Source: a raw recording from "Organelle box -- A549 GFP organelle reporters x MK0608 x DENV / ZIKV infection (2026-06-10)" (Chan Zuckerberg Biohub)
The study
Live A549 human lung adenocarcinoma cells carry one GFP organelle marker and one mCherry virus reporter, and are filmed in 3D on a spinning-disk confocal, infected or not, with MK-0608 (an inhibitor of viral genome replication) or its solvent DMSO.

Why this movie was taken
It is one of 15 fields of well D3 (dengue virus plus 30 uM MK-0608); companion wells are uninfected with drug, uninfected with DMSO, and infected with DMSO. Top left: GFP-G3BP1, a stress-granule marker (maximum projection, perhaps not the whole cell depth). Top right: label-free phase, one plane. Bottom left: mCherry pAL40, a DENV infection sensor; from general knowledge, such sensors are anchored in the endoplasmic reticulum and move into the nucleus when the viral protease cuts them. Bottom right: merge, GFP green, mCherry magenta. 0.352 µm per pixel. Only 4 frames, at 0, 6, 12 and 18 h after the first; filming began a few hours after virus was added, dose not given. Cells can move, divide or detach unseen between frames. Contrast is fixed, gamma 0.7, and the brightest parts can saturate; bleaching, drift and focus are uncorrected. Fields of one well may overlap and are not independent replicates. The field was not chosen for its content and may be uneventful.

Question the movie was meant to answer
In cells given dengue virus and MK-0608, do the distributions of G3BP1 and of the infection sensor, or the cells' appearance, change over 18 h, and if so when and in which cells?

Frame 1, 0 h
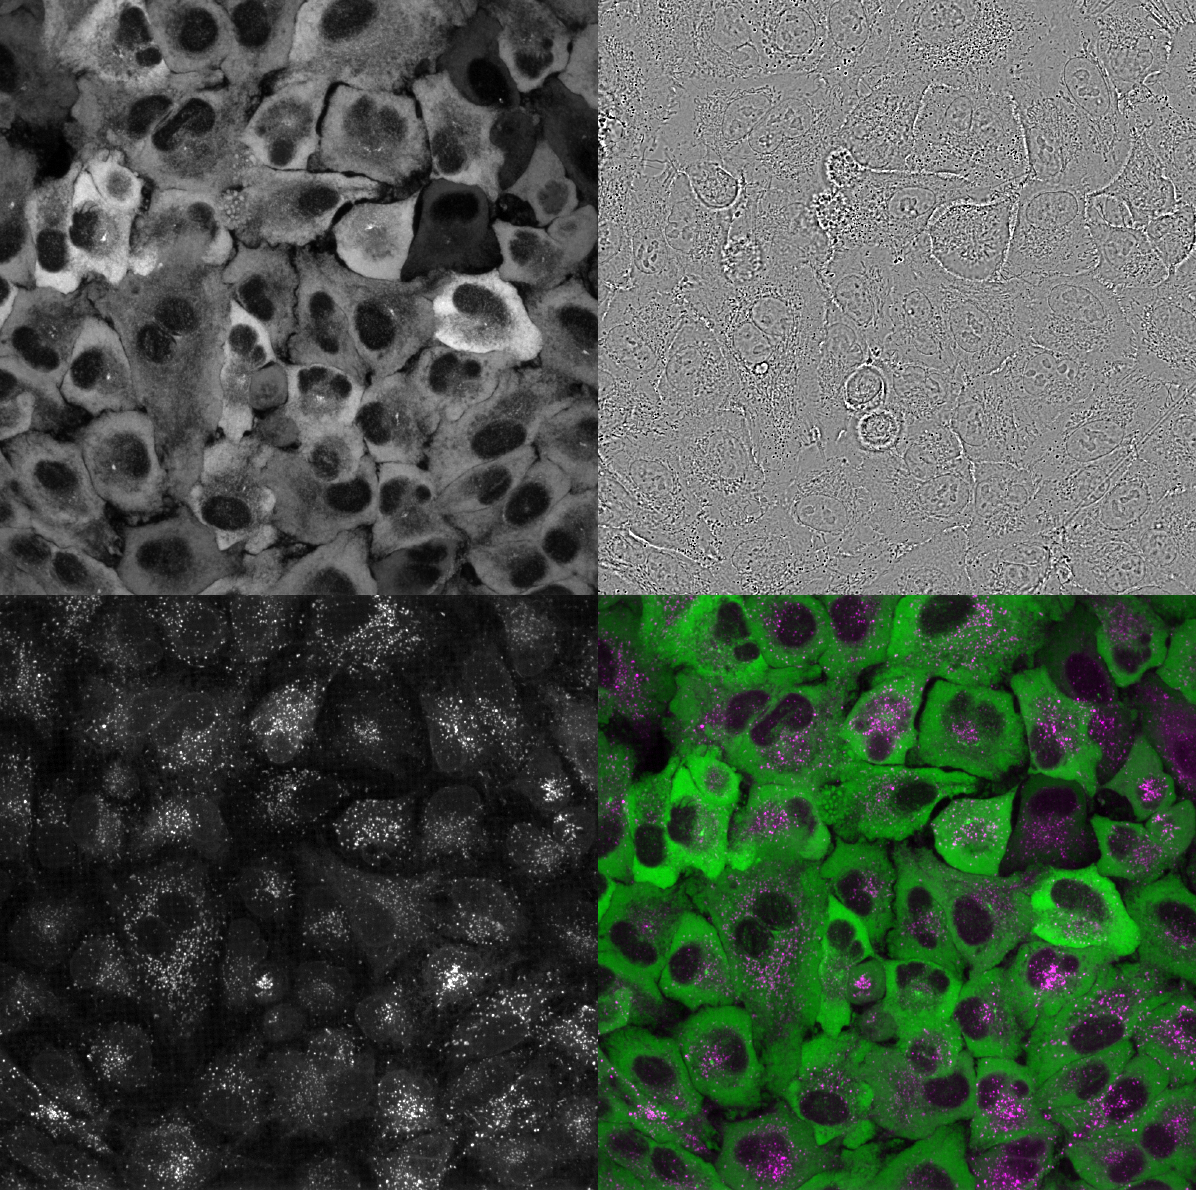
These A549 lung epithelial cells form a nearly confluent sheet in which two reporters follow the contest between dengue virus and host. G3BP1 is an RNA-binding protein that normally stays dissolved in the cytoplasm. When stress stalls translation and frees mRNA, it condenses with that RNA into stress granules, a response that dengue is known to dampen. The sensor should be held at the ER until the viral protease cuts it and its mCherry enters the nucleus. That protease is made from viral RNA, so MK-0608, by blocking genome replication, should keep it scarce. The experiment asks whether either reporter moves over 18 h.

At this point the cells look unstressed by this measure: G3BP1 fills the cytoplasm smoothly and is largely excluded from nuclei. Single bright specks beside some nuclei are too few to resemble a stress-granule response; they may be centrosomal. Brightness differs widely between neighbours, probably reflecting uneven expression. The sensor lies mostly in cytoplasmic puncta, often clustered near the nucleus, rather than in an ER network; some may be mCherry persisting in lysosomes. No nucleus is clearly filled, so there is no convincing sign of cleavage. Most cells are spread, several have two or lobed nuclei, and a few are rounded, whether dividing or dying is unclear.

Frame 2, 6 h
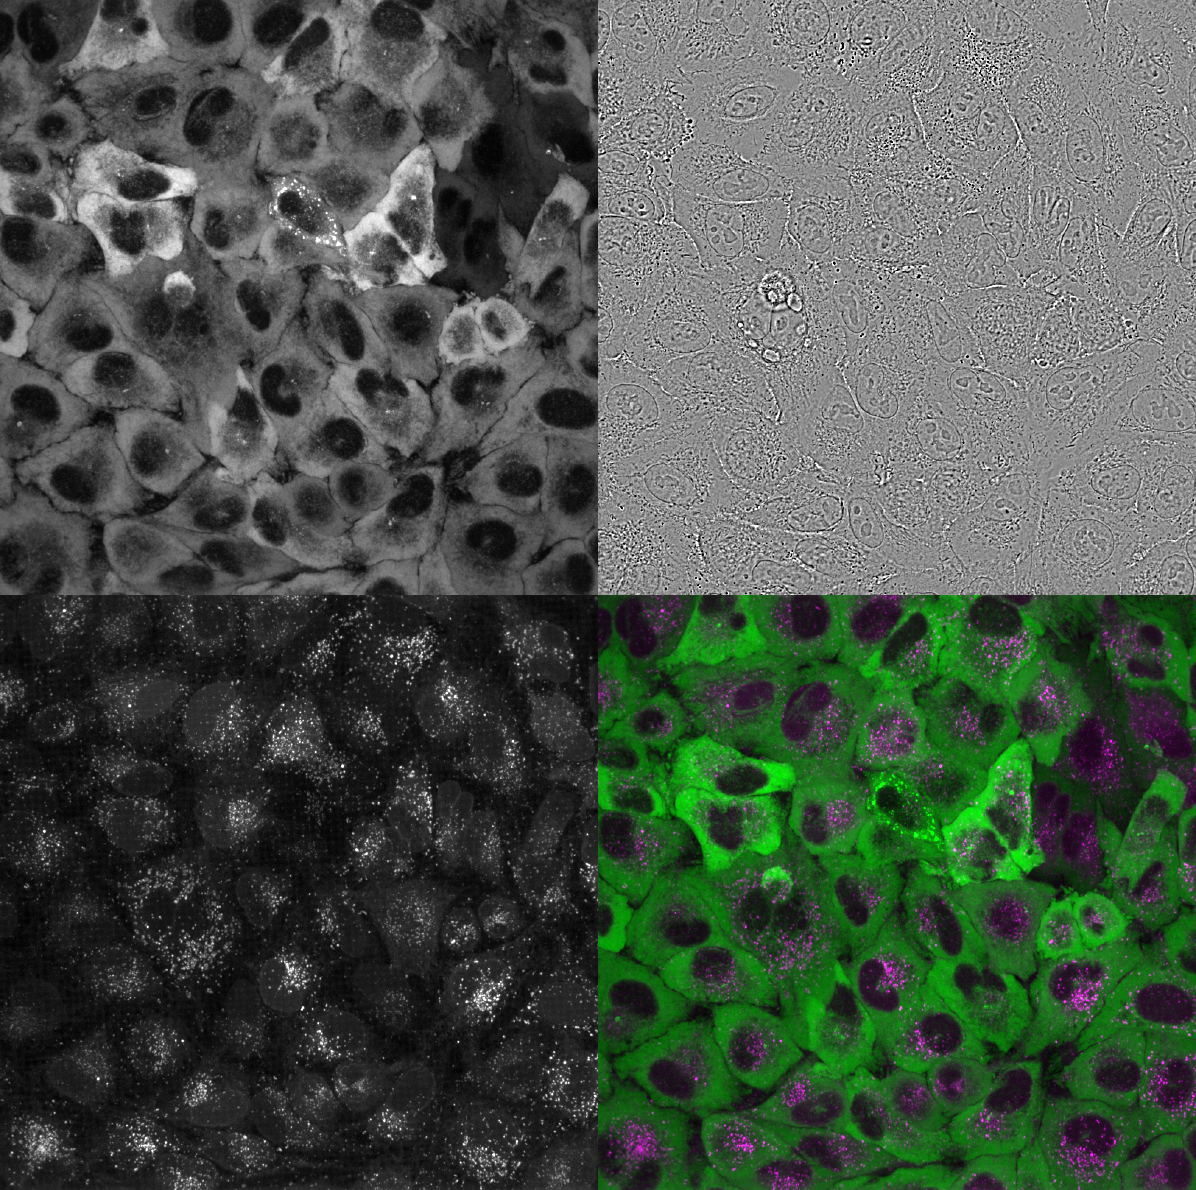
One cell has condensed much of its G3BP1 into dozens of bright cytoplasmic foci, leaving the cytoplasm between them darker than in its neighbours; at 0 h every cell in that place had diffuse G3BP1. This looks like a stress-granule response: free mRNA and G3BP1 probably assembled after translation stalled. Viral RNA sensed by PKR could cause that, but so could unrelated stress or G3BP1 overexpression. Its nucleus stays dark for the sensor, so protease cleavage is not evident, though its sensor level looks low. Neighbours keep G3BP1 diffuse, so the response belongs to this cell rather than to the drug or virus acting across the sheet.

Elsewhere the sensor remains in perinuclear puncta; the faint nuclear haze in some cells was present at 0 h and also occurs in uninfected wells, so it is not a shift. The infected well without drug already shows weakly filled nuclei at this time, which suggests that MK-0608 is holding viral protease back here.

The cells still proliferate: a strongly G3BP1-expressing cell appears replaced by two small, rounded daughters. A blebbed, vacuolated body with a G3BP1-rich cap now sits on the large binucleate cell and is probably a dying cell or its remains; vacuoles also ring that cell's two nuclei and may be its own. The pair of smooth rounded cells seen at 0 h is gone, having respread or detached unseen.

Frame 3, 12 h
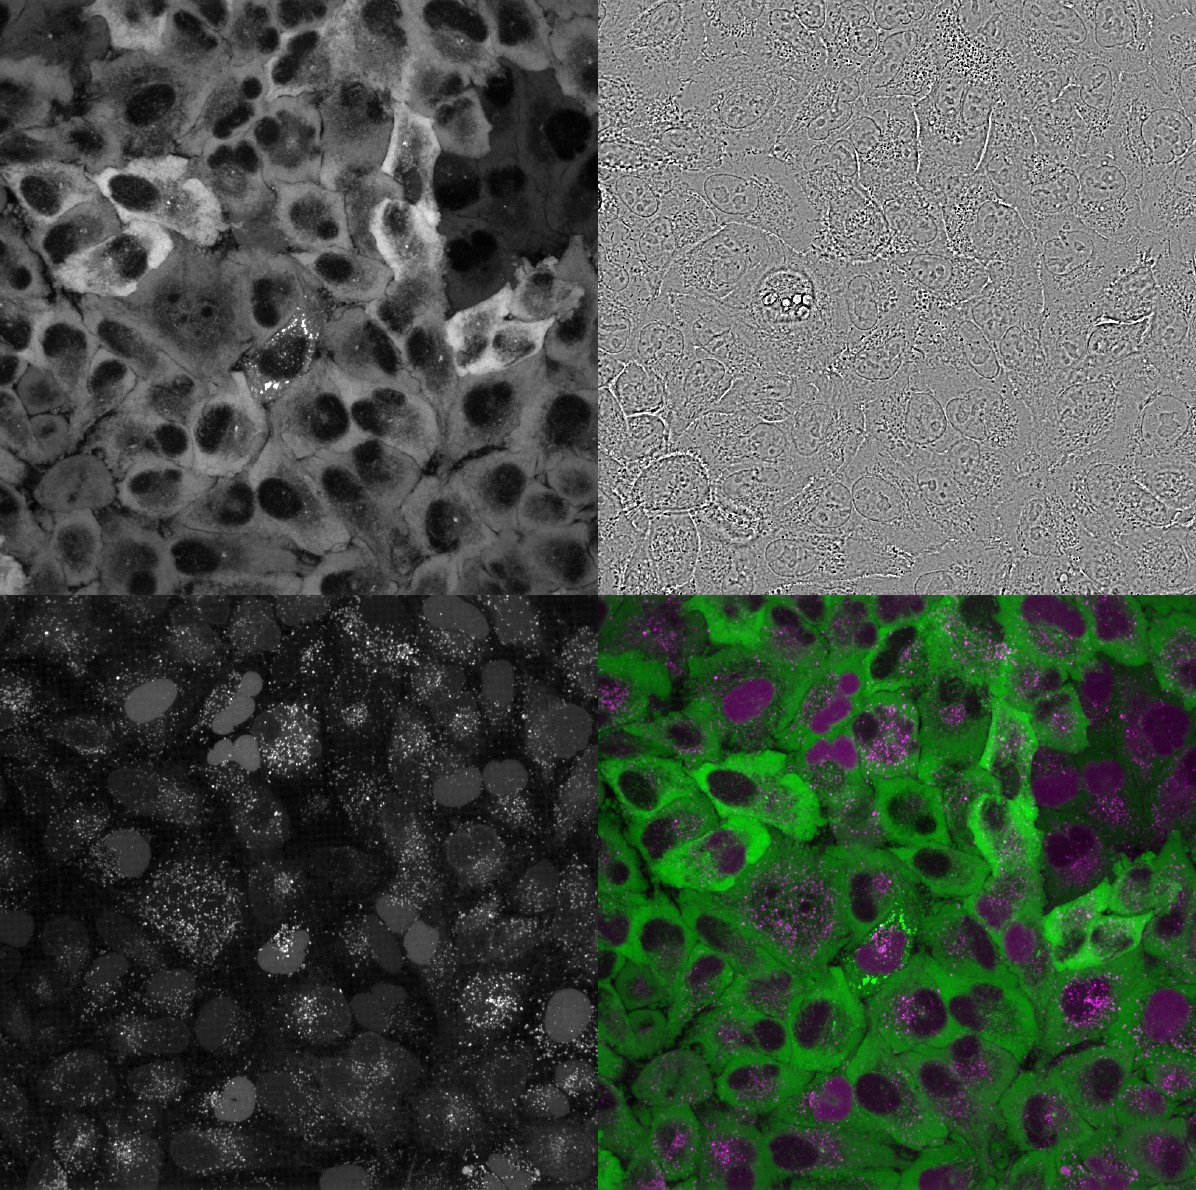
The main change is that the infection sensor now fills a minority of nuclei evenly, roughly one in seven, while most stay dark or faint. The mCherry has probably been cut free of the ER and imported, meaning that some cells make active protease despite MK-0608, from incoming genomes or incompletely blocked replication. Drug-independent leakage is unlikely: at the same time no nuclei fill in uninfected cells, with or without the drug. The drug does seem to slow the process, because about half the nuclei are already filled in the infected well without it. Most of the filled cells, including several with lobed nuclei, keep G3BP1 diffuse, so sensor release does not by itself bring stress granules. Dengue's known suppression of granules [PMC5225315] would fit, but so would an absence of stress.

One cell has large G3BP1 clumps and a sensor-filled nucleus. It is probably not the 6 h granule cell: it sits well away, has stronger sensor puncta, and lies where a cell with diffuse G3BP1 was. No cell at the 6 h site carries granules now, so those condensates probably dissolved, unless that cell moved or was lost.

Proliferation continues: the bright daughters have respread, and a large rounded cell without nuclear G3BP1 exclusion, crossed by a faint G3BP1-poor bar, is probably in metaphase. On the binucleate cell the ring of vacuoles has given way to one vacuole-filled sphere about 18 µm across, without the G3BP1-rich cap, perhaps being engulfed. That cell's nuclei are no longer distinct, either masked by the sphere or because it is dividing.

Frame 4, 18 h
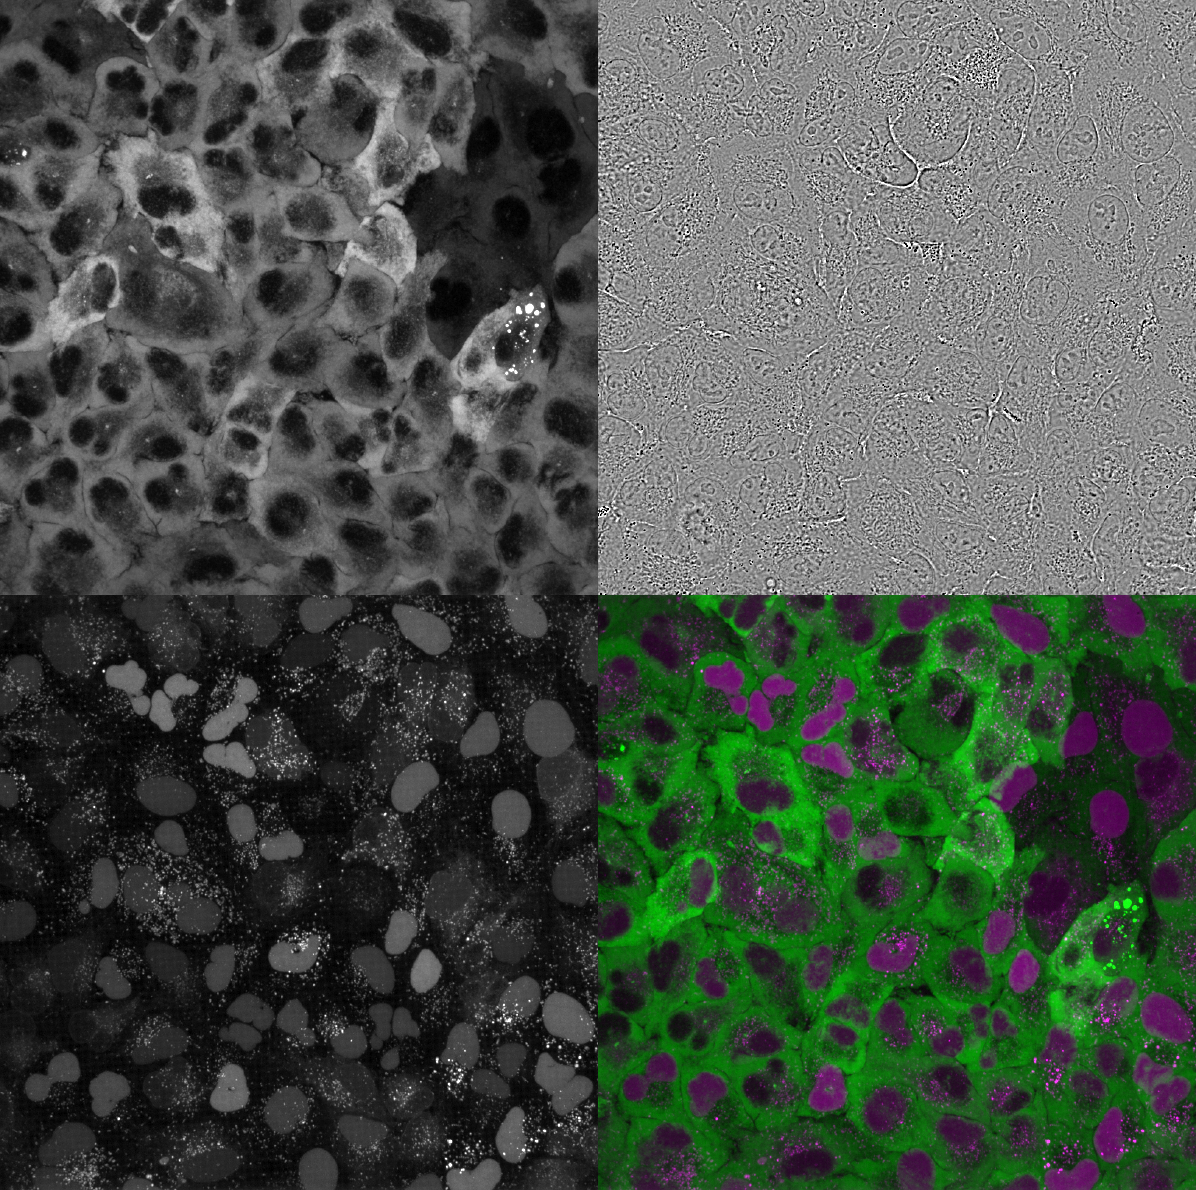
The sensor shift has spread and strengthened: about half the nuclei are now filled, several more brightly than at 12 h, including those of cells with very little G3BP1, while others stay dark or faint. Freed mCherry is probably accumulating as protease activity persists despite MK-0608. Slow drug-independent release does not explain it, because uninfected cells, with or without the drug, still show essentially no filled nuclei. This field now resembles the infected well without drug at 12 h, so the drug appears to delay infection by roughly 6 h rather than prevent it.

Stress granules look transient. The 12 h granule cell appears to remain, recognizable by its filled nucleus and clustered sensor puncta, but its G3BP1 is now diffuse. Its condensates probably dissolved as translation recovered, arguing against irreversible aggregates. Meanwhile a different cell, in the G3BP1-rich group bordering the dim cells, has formed rounded foci up to about 3 µm across, and a sliver of another cell at the field edge holds a few. The first cell's nucleus is evenly but only moderately filled with sensor, so it too has probably released mCherry. Most filled cells still lack granules, so cleavage is clearly not sufficient for condensation; high G3BP1 may favour it here.

The sheet stays nearly confluent without widespread death. The vacuolated body is gone, digested or detached unseen, leaving a few small vesicles, and the large cell again shows two nuclei, now moderately filled with sensor. No clear new mitosis stands out.

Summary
Two reporters followed dengue and the cell's response to it. The ER-anchored sensor should release mCherry to the nucleus when viral protease cuts it, and MK-0608 should limit that protease by blocking RNA replication. G3BP1 is diffuse until stalled translation frees mRNA, when both condense into stress granules. At 0 h, G3BP1 was diffuse and the sensor was mostly in perinuclear puncta, not an obvious ER network. At 6 h, one cell made many granules without nuclear sensor. By 12 h, the sensor filled about one nucleus in seven, including that of one granule-bearing cell. By 18 h, about half were filled, and more strongly. The 12 h granule cell had apparently dissolved its condensates, and a G3BP1-rich cell with a moderately filled nucleus had formed large new ones. Cells apparently kept dividing, and the sheet stayed nearly confluent. Uninfected fields, with or without drug, showed essentially no filled nuclei, so the shift reports infection. Sensor release was therefore common while clear granule responses stayed rare: release did not suffice for granules, although the two late granule cells had both released sensor.

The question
Largely answered. The sensor distribution changes: no shift at 0 or 6 h, a minority of filled nuclei at 12 h, about half at 18 h, with some nuclei still dark. A second field of the same well behaved alike. In an infected field without drug, about 30% were already filled at 6 h and half at 12 h, and at 18 h they stood out more strongly. MK-0608 therefore seems to delay protease activity by roughly 6 h without abolishing it, though this compares single wells and few fields. G3BP1 changes conspicuously in one cell each at 6, 12 and 18 h, plus a sliver of another at the edge at 18 h, and stays mainly diffuse elsewhere. No comparable granule cell was seen in three uninfected fields, while the infected field without drug had several at 18 h, so granules may follow infection; numbers are too small to be sure. Appearance changes little: no widespread cell death or sheet loss is visible. Six-hour gaps leave onset times and many cell identities uncertain, and could miss brief granules.

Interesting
1. The granule responses look brief and asynchronous: one cell at a time, and the 12 h cell had cleared by 18 h. Earlier work found few, sporadically oscillating granules in dengue-infected liver cells in one study and none detectable in another [PMC5225315]. Cells may make granules in a short window before the virus suppresses them. Confidence is moderate to low. Film every few minutes, and co-stain eIF3B and viral double-stranded RNA.

2. Several cells with very low G3BP1 have brightly filled nuclei at 18 h, but across the field nuclear sensor did not correlate with G3BP1 level or with nuclear lobing, and lobed nuclei are common in uninfected wells. In liver cells G3BP1 acts against dengue redundantly with G3BP2 and CAPRIN1 [PMC4081823], so low reporter alone need not favour infection; the reporter also does not show endogenous G3BP1. Titrate all three proteins and score sensor release.

3. A vacuolated body on the large binucleate cell lost its G3BP1-rich cap between 6 and 12 h, became a single sphere, and was gone by 18 h. The large cell may have engulfed and digested a dying neighbour, though detachment, or vacuoles of the large cell itself, are possible. Confidence is moderate to low. Film every few minutes with membrane and lysosome markers.

